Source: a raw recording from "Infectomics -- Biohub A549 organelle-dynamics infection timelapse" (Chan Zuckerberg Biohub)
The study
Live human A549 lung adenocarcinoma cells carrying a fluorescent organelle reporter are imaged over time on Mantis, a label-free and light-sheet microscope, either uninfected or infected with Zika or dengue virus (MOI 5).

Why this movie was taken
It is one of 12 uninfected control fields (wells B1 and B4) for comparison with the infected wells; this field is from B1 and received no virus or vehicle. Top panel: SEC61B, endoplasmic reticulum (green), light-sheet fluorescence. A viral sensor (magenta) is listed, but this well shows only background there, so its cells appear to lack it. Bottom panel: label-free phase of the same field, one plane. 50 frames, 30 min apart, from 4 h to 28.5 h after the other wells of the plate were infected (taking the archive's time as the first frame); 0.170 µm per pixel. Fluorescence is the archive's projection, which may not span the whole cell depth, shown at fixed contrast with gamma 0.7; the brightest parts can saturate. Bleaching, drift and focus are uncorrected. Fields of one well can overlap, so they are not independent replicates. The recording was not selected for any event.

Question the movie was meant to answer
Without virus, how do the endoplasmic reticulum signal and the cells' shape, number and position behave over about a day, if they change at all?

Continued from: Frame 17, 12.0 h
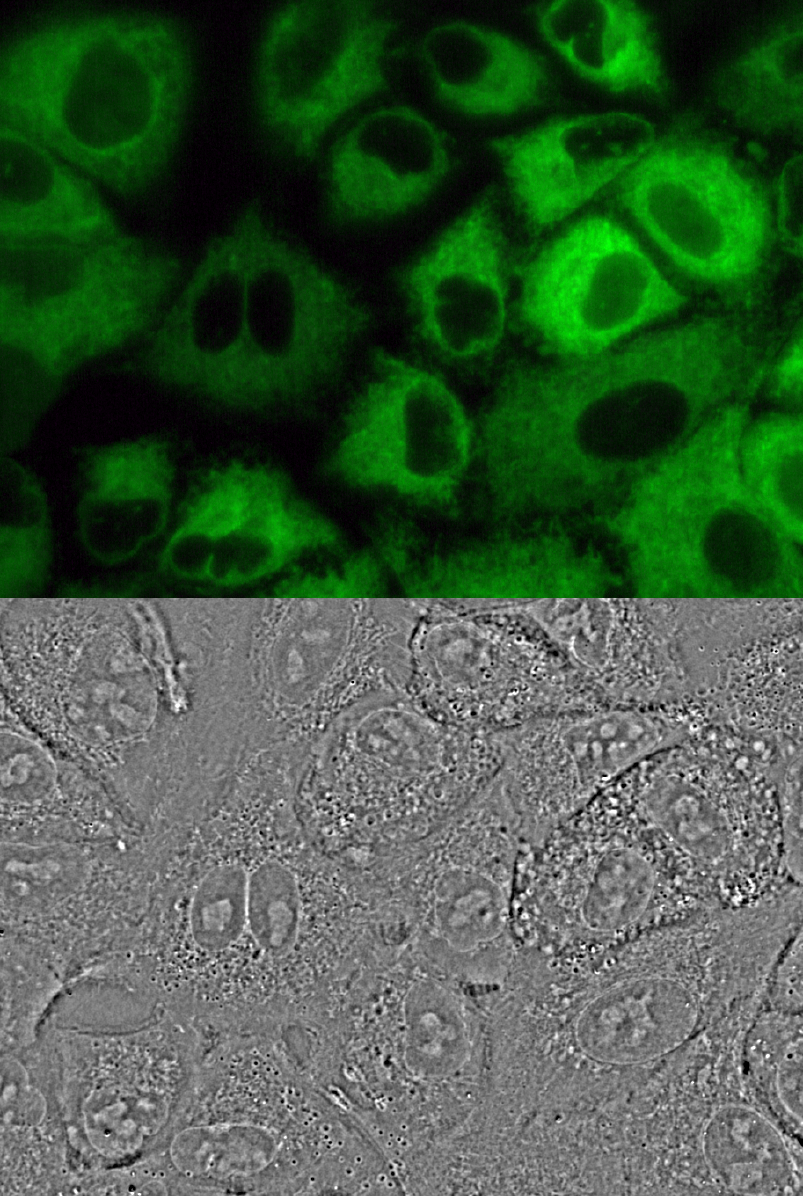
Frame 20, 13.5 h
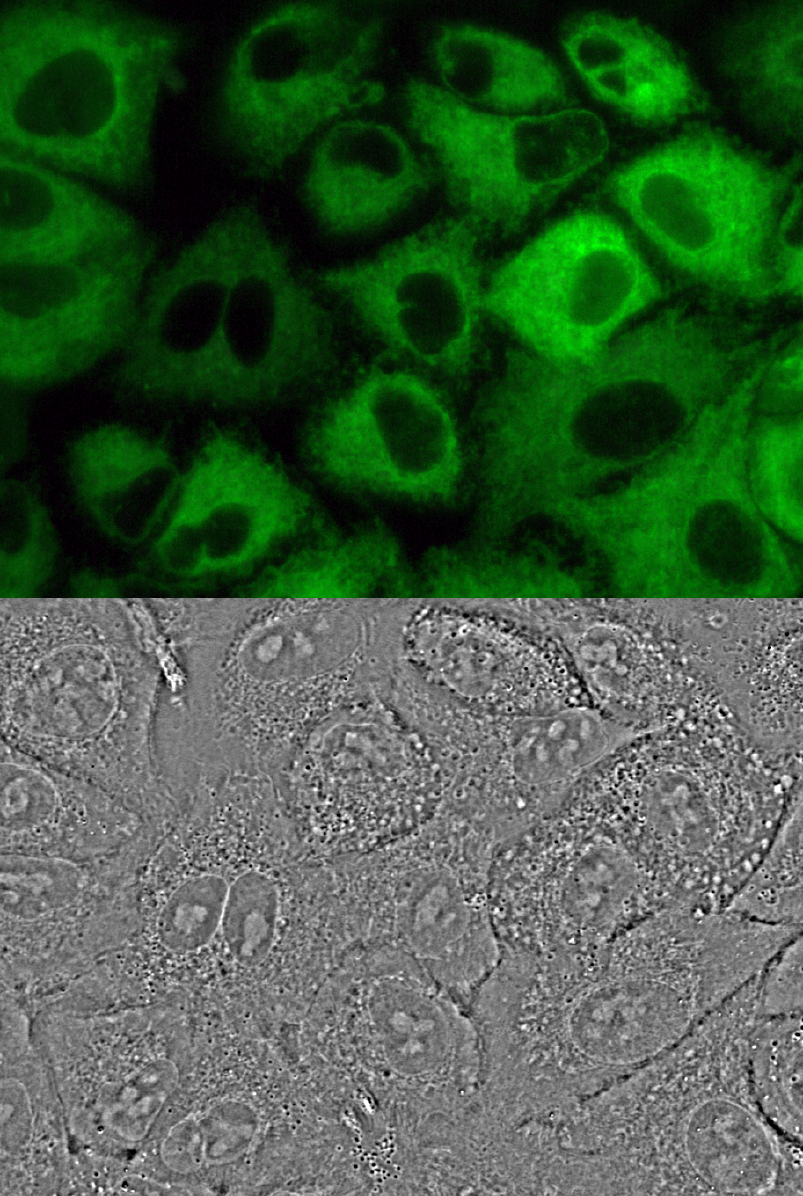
No new division appears, and the recent daughters go on spreading into interphase shape while the remaining space is shared out. The daughter above the bright pair has extended its ER-filled body away from the edge sister, and phase shows several distinct nucleoli in its broader nucleus. Reporter-positive spots and folds still cross its nuclear area. Its probable sister is still mostly cut off at the edge, where only part of its nucleus shows.

Of the upper pair, the daughter that had flattened first has now withdrawn its thin margin and become compact by 13.5 h. It keeps a visible nucleus and nucleoli, so it looks contracted rather than mitotic. Its slower sister, just above, never flattened fully and is still thick and granule-rich, so both daughters of this division are now tall cells. The bright pair instead flattened, and their granules spread apart.

In phase, the smooth bare pocket near the lower gap edge shrank steadily and was almost closed by 13.5 h, yet the area stays SEC61B-poor, as expected if thin lamellae advance before ER. The triangular cell's upper daughter retains its nuclear infold. Field-wide ER blur at 12.5 h was defocus, since network returned by 13.0 h.

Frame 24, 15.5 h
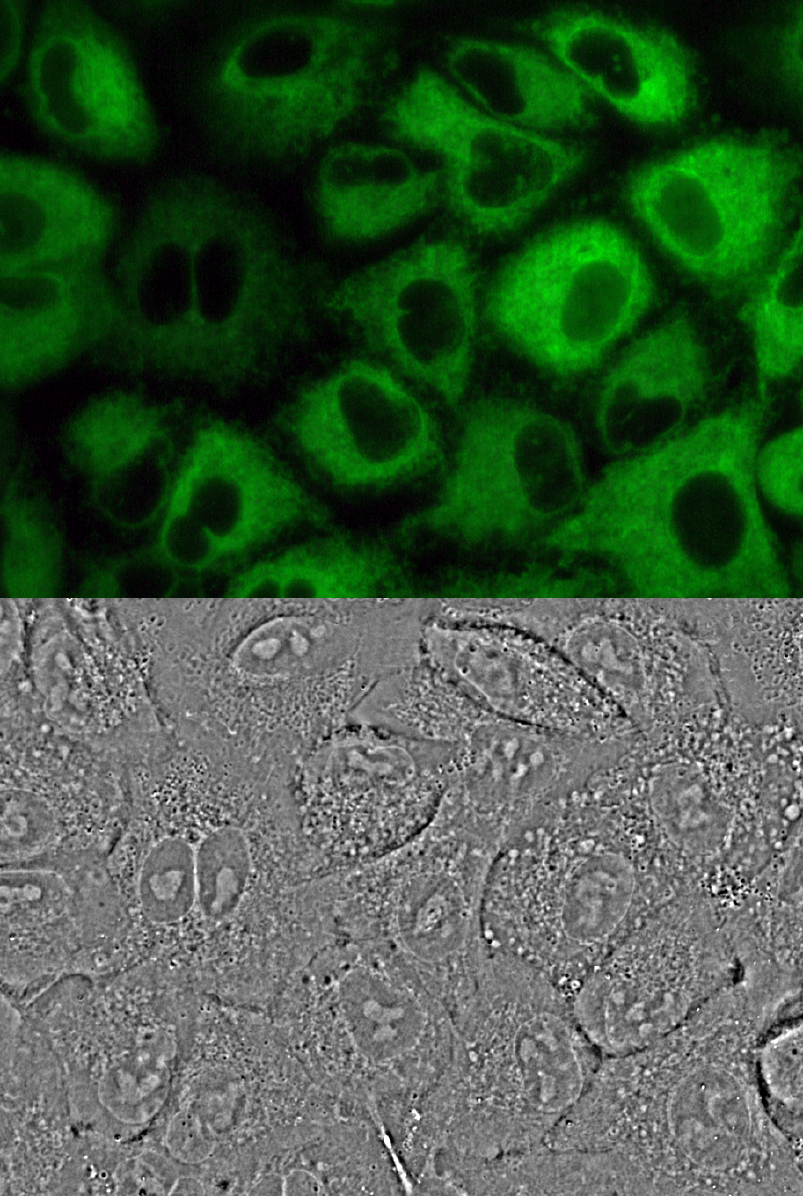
Two more flat cells divided, bringing the virus-free count to about seven in 11.5 hours. In the large, weakly labelled ER cell below the bright pair, the smooth nuclear rim broke up and nucleoli disappeared by 14.0 h while the cell was still broadly spread, so envelope breakdown probably preceded full rounding. By 14.5 h two compact daughters remained joined by a thin bridge, consistent with late cytokinesis. They flattened by 15.0 h, and their small, reporter-crossed nuclear areas then widened and cleared as the envelopes presumably expanded.

The upper-left cell rounded by 14.0 h and gave a smaller daughter by 14.5 h, with a probable sister at the edge; the visible daughter has since re-spread and elongated. The compact cell at the right edge lacks a nuclear shadow and may be mitotic, but it is cut off.

The earlier edge sister's nuclear strands have largely cleared, so they were not lasting partitions; its counterpart keeps reporter-positive spots, and the triangular cell's upper daughter keeps its infold.

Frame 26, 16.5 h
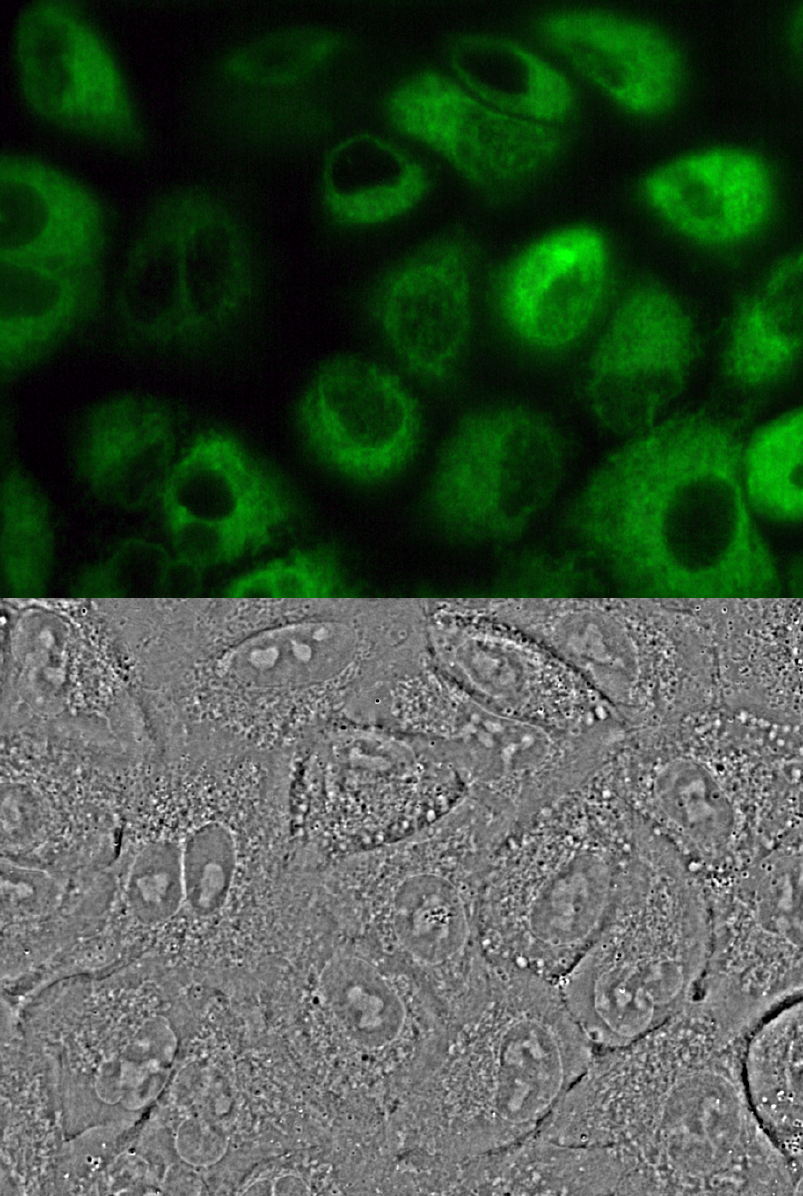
The sheet is mostly in interphase, with no new division. At 16.5 h the ER seems to shrink inward, but phase shows the cells still spread, so this is probably a higher focal plane rather than ER loss. Many flatter cells now show SEC61B mesh over the nucleus, probably the upper nuclear envelope and overlying ER. The thick, granule-rich cell keeps a clear nuclear shadow, as expected if its nucleus sits taller.

Movement is modest. The right-hand daughter of the weakly labelled ER cell has pushed a spread margin up between the bright pair, and its ER body had lengthened that way by 16.0 h. Its nucleus was kidney-shaped with reporter-positive infolds then, so reshaping continues after division. A cell near the lower gap edge, whose nucleus has been deeply cleft since about 8 h without any division, now shows two unequal compartments in both channels; they were still joined at 15.5 h, so a bridge out of plane probably links them.

The compact edge cell, a sphere at 15.0 h, is still rounded without visible daughters, but from 16.0 h a small SEC61B-poor area shows at the cut edge. That could be a nucleus re-forming after division beyond the field, or a contracted interphase cell.

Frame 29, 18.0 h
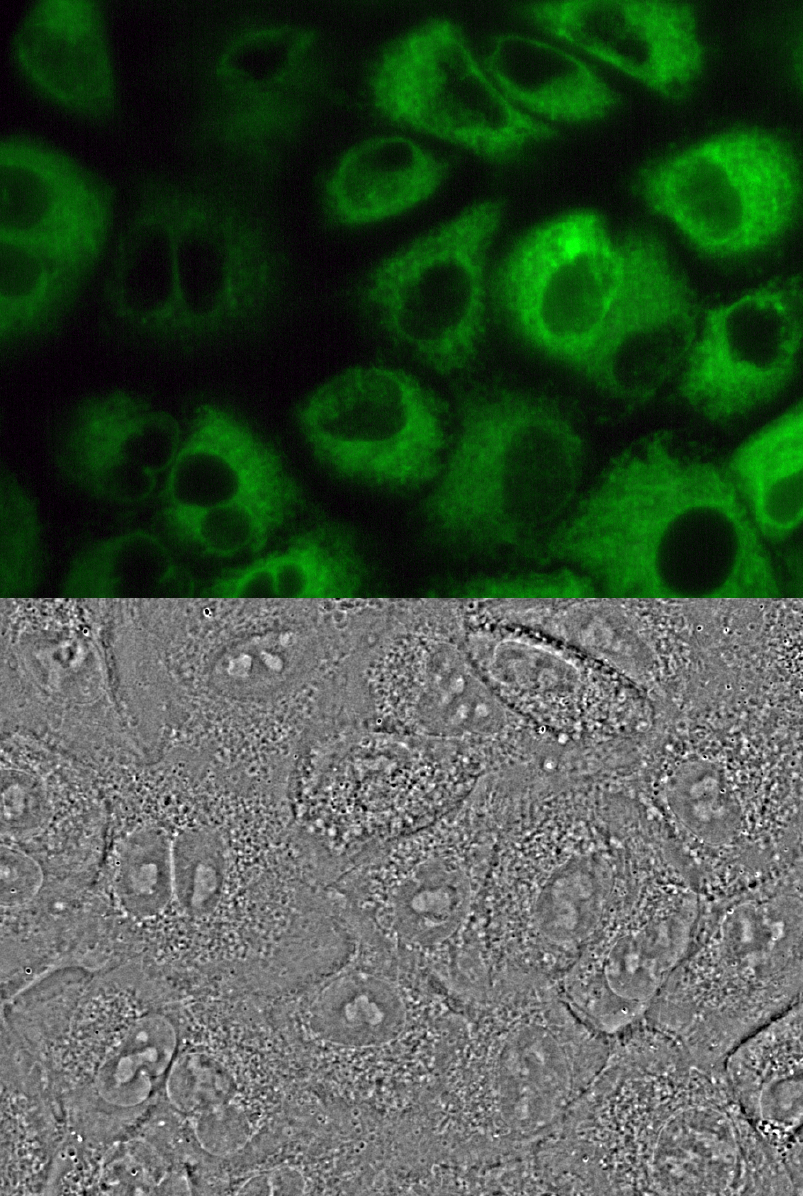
The sheet remains in interphase with no visible division; the main events are re-spreading and local rearrangement. The compact cell at the right edge has relaxed: by 18.0 h it has a more angular, flatter margin, a broad SEC61B-poor nucleus and a visible nucleolus in phase. It could be a daughter whose sister lies out of view, or a cell that merely contracted, so it should not be counted as a division.

Nuclear shadows and peripheral ER faded further at 17.0 h, then returned together across the field, supporting a focal shift rather than ER loss. In the lower plane, the thick granule-rich cell now shows a smaller shadow, as expected if its nucleus sits high.

The cell beside that edge cell has shifted inward, bringing its nucleus into view. The brightest cell's granules have dispersed from its rim, suggesting flattening. The unequal nuclear compartments persist with SEC61B between them, favouring lasting lobes or separate nuclei over a passing fold.

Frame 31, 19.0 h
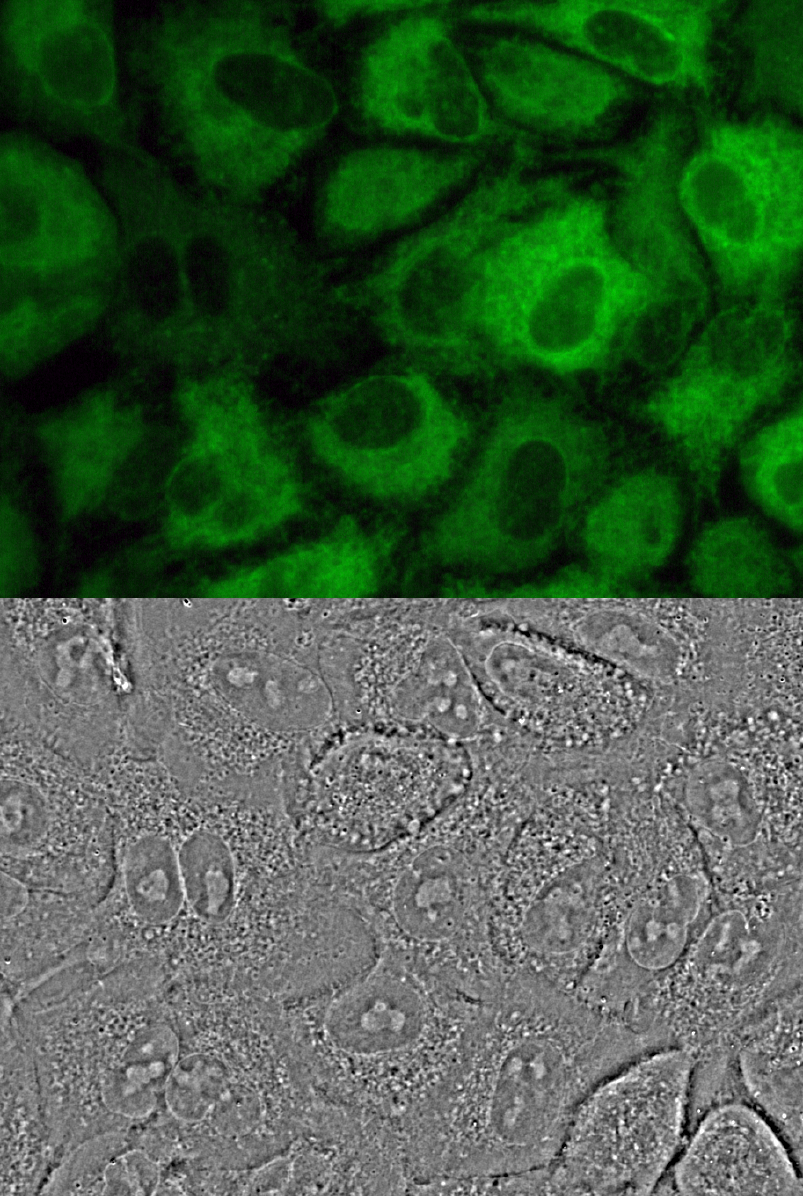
One more division has taken place, bringing the virus-free count to about eight in 15 hours. The large ER cell at the lower right was spread at 18.0 h, with a smooth nuclear shadow. By 18.5 h it was a sphere whose reporter-poor area had become small and irregular, with bright SEC61B streaks around it. The nuclear envelope had therefore probably broken down, leaving ER membrane around the spindle and chromosomes, though neither is resolved. By 19.0 h two compact daughters lie side by side. One has a small slit-like nuclear area, while the other's is still filled with reporter. One daughter already looks angular, probably re-adhering.

Elsewhere, more peripheral ER is visible and both thick, granule-rich cells have lost their nuclear shadows, although phase still shows a nucleus in the upper one. This fits a section nearer the substrate rather than ER growth or envelope breakdown. The unequal nuclear compartments were still present at 18.5 h but are now unclear, so that question stays open.

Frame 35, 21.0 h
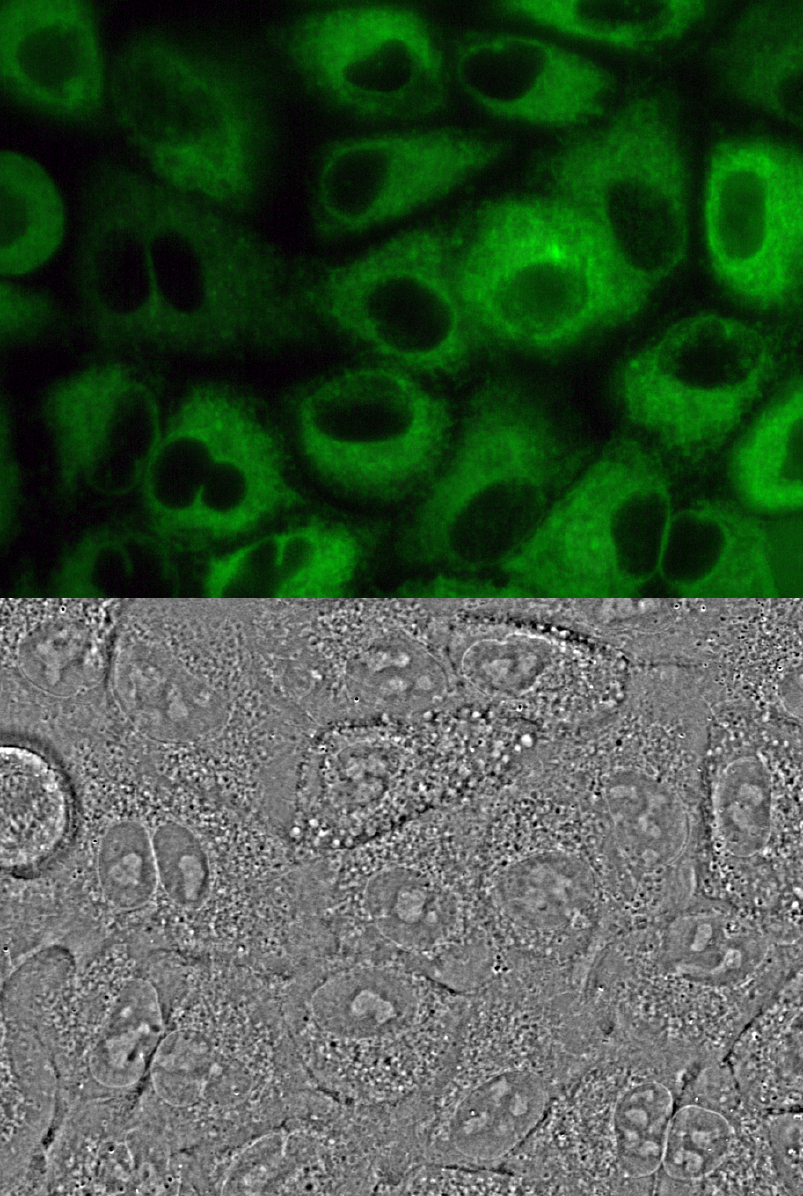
The latest pair has completed its return to interphase, while another cell has probably entered mitosis. The lower-right daughters were re-spreading by 19.5 h. Their nuclear areas then cleared and widened, and by 21.0 h smooth SEC61B rims lie close together and phase shows nucleoli, as expected if the new envelopes expand with nuclear import. The left-edge cell was still spread at 20.5 h but is a compact sphere now, with ER around a reporter-poor center; it is cut off, so division must confirm mitosis.

Beside the brightest cell, a neighbor's nucleus moved about 14 µm, narrowing into a crescent at 20.0 h before becoming oval again, probably dragged or squeezed as both cells shifted. The brightest cell has kept a dense juxtanuclear SEC61B spot since 20.0 h, perhaps stacked ER.

Nuclei darkened and peripheral network faded field-wide while the cells stayed spread, fitting a higher focal plane. The lower-left cell's deeply cleft nucleus now appears joined between its lobes, favoring lobes over separate nuclei there.

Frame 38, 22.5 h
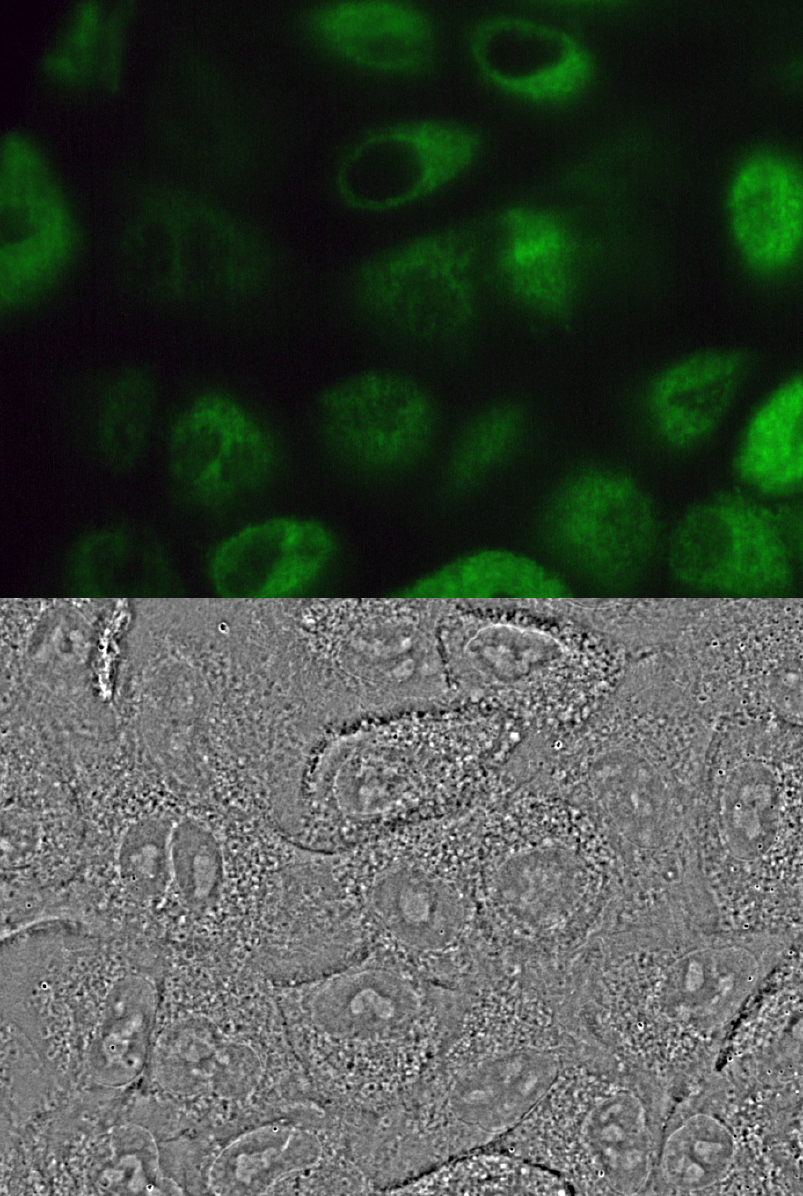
The left-edge cell has divided, confirming the suspected mitosis and bringing the virus-free count to about nine. Its sphere had become two compact daughters by 21.5 h, and by 22.0 h both had lost their bright phase rim, so re-adhesion again began within about half an hour. At 22.5 h their ER bodies merge at the field's edge, where phase shows a nucleolus in the visible part.

Peripheral ER faded steadily across the field while cells stayed spread in phase, so the section probably climbed toward the cell tops; this is not ER loss. Most flat cells now show only a mesh-like cap over the nucleus, whereas both thick, granule-rich cells keep clear nuclear shadows, supporting taller nuclei. The brightest cell's dense juxtanuclear ER persists, so it probably extends high in the cell.

A cell at the lower edge now shows a thick, granular rim and strong SEC61B. It may be contracting, moving in or rounding for mitosis, and cannot yet be counted.

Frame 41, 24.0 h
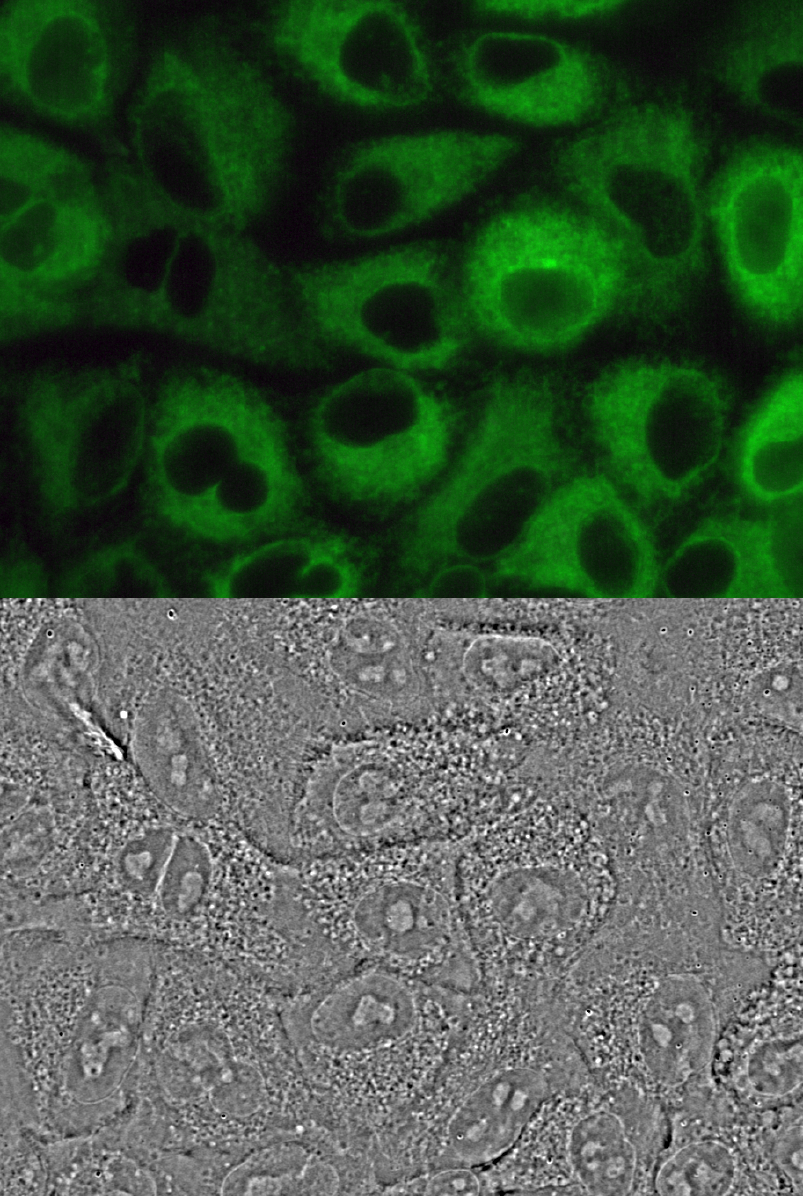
The virus-free sheet stays in interphase, with no new division in 90 minutes. The cell at the lower edge has lost its thick rim without visible daughters. By 24.0 h a SEC61B-rimmed nucleus with a nucleolus in phase occupies that site, so contraction or movement past the edge is likelier than mitosis, although it may be a neighbor.

Perinuclear ER and clear nuclear shadows returned across the field, blurred briefly at 23.5 h, then sharpened, while cells stayed spread in phase. This supports a shift toward mid-nuclear level rather than ER growth. The central thick cell's shadow shrank as others widened, again fitting a taller nucleus. The brightest cell's dense ER now ends in a compact spot at its flattened nuclear margin, perhaps stacked membrane.

The lower-left cleft nucleus still has two lobes, apparently joined by a narrow bridge, so this shape persists. At the left edge, two reporter-poor areas share one ER body; these could be the recent daughters' nuclei or one lobed nucleus. The thick right-edge cell has shifted inward, bringing its nucleus into view.

